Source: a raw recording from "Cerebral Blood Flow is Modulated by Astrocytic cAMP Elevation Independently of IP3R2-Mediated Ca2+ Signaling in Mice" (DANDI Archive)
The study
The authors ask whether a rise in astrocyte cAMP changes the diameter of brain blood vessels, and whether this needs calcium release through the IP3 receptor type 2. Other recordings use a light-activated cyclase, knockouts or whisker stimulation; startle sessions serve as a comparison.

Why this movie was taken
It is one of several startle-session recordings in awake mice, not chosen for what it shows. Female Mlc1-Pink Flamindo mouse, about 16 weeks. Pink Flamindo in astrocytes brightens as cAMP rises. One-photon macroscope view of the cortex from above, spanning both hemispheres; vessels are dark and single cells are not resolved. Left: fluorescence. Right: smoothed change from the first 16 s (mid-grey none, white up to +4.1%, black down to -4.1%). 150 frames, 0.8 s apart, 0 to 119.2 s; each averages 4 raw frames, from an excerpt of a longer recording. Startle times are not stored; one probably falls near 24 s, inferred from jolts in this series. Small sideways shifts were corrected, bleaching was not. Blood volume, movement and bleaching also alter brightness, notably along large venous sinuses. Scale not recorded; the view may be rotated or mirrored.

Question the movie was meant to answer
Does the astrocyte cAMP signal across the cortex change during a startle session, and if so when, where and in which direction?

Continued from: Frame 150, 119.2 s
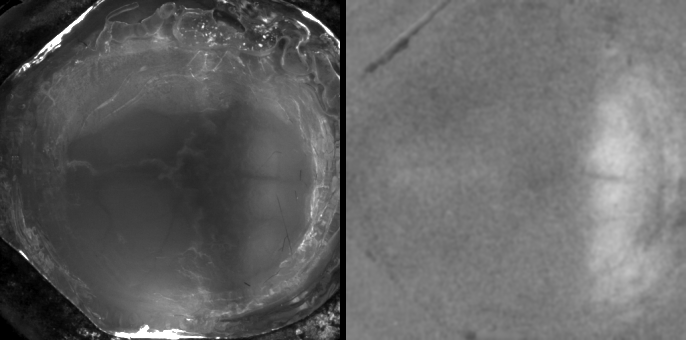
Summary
Astrocytes carrying Pink Flamindo report cAMP, while blood absorbs some of their light. From other work, prolonged noradrenaline release raises astrocyte cAMP over 30 to 40 s, whereas abrupt air puffs did not detectably raise it in cortex (PMC6981284). Here astrocytes stayed at rest until about 22 s. Near the probable startle (24.0 to 25.6 s), the Y of probable venous sinuses flashed brighter with a jolt, and cortex brightened by about 1.5%. By 28.0 s the flash had collapsed and cortex was dimming, to about 1.2% below rest by 30 s, probably from added blood. From 31 to 34 s the sinuses, then smaller vessels, turned brighter than at rest and stayed so through 44.8 s, fitting reduced or better-oxygenated blood. A similar sequence followed the 68 s jolt.

Tissue beyond the confluence rose from about 38 s to 2.4% at 60 s. Its centre surged to the map limit at 65.6 s; the tissue fell to about 1% by 71.2 s, climbed to 2.8% by 83 s and ended near 1.8%, after a last jolt at 115.2 s. Local astrocyte cAMP could explain the slow part; blood or movement better explains the fast swings.

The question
The movie answers this partly. Pink Flamindo fluorescence clearly changes, but no sustained cortex-wide cAMP rise appears. Cortex beside the midline stays near baseline, with only weak brightening along it, and dims by about 1% around 30 and 71 s; added blood could mask a small rise or mimic a small fall. The only candidate cAMP signal is an increase beyond the confluence, beginning about 14 s after the probable startle and clear at 60.0, 85.6, 103.2 and 119.2 s. Its first seconds coincide with blood recovery everywhere; it separates from the veins after 45 s and again after 78 s. That tissue is probably cerebellum or midbrain rather than cortex. The Y at 24.0 to 25.6 and 44.8 s is vascular. Without stored startle times or a blood correction, neither trigger nor cAMP origin is proven.

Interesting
1. The slow rise is strongest in tissue beyond the confluence, and four other mice in startle sessions show a similar slow rise there after 24 s. If this is cerebellum, where mouse MLC1 is more strongly expressed, notably in Bergmann glia (PMC7862579), these glia may accumulate cAMP more readily than cortical astrocytes, or simply express more sensor or hold less masking blood. Confidence: high for the pattern, low to moderate for cAMP. Test with histology, a cAMP-insensitive sensor and beta-receptor block.

2. Veins show a fast flash with movement, then delayed clearing lasting 10 s or more, after both main jolts. Pressure could drive the first and oxygenated inflow the second. Confidence: moderate for two processes, low for causes. At 87.2 to 88.0 and 115.2 s jolts gave no flash, so movement alone is insufficient. Test with timed startles, muscle recording and multiwavelength haemoglobin imaging.

3. One oblique sinus responds more strongly, clearly at 32.0 and 73.6 s. Drainage may be unequal, or the window or head tilt may differ between sides. Confidence: high for the asymmetry, low for its cause. Test across animals with angiography and flow imaging.

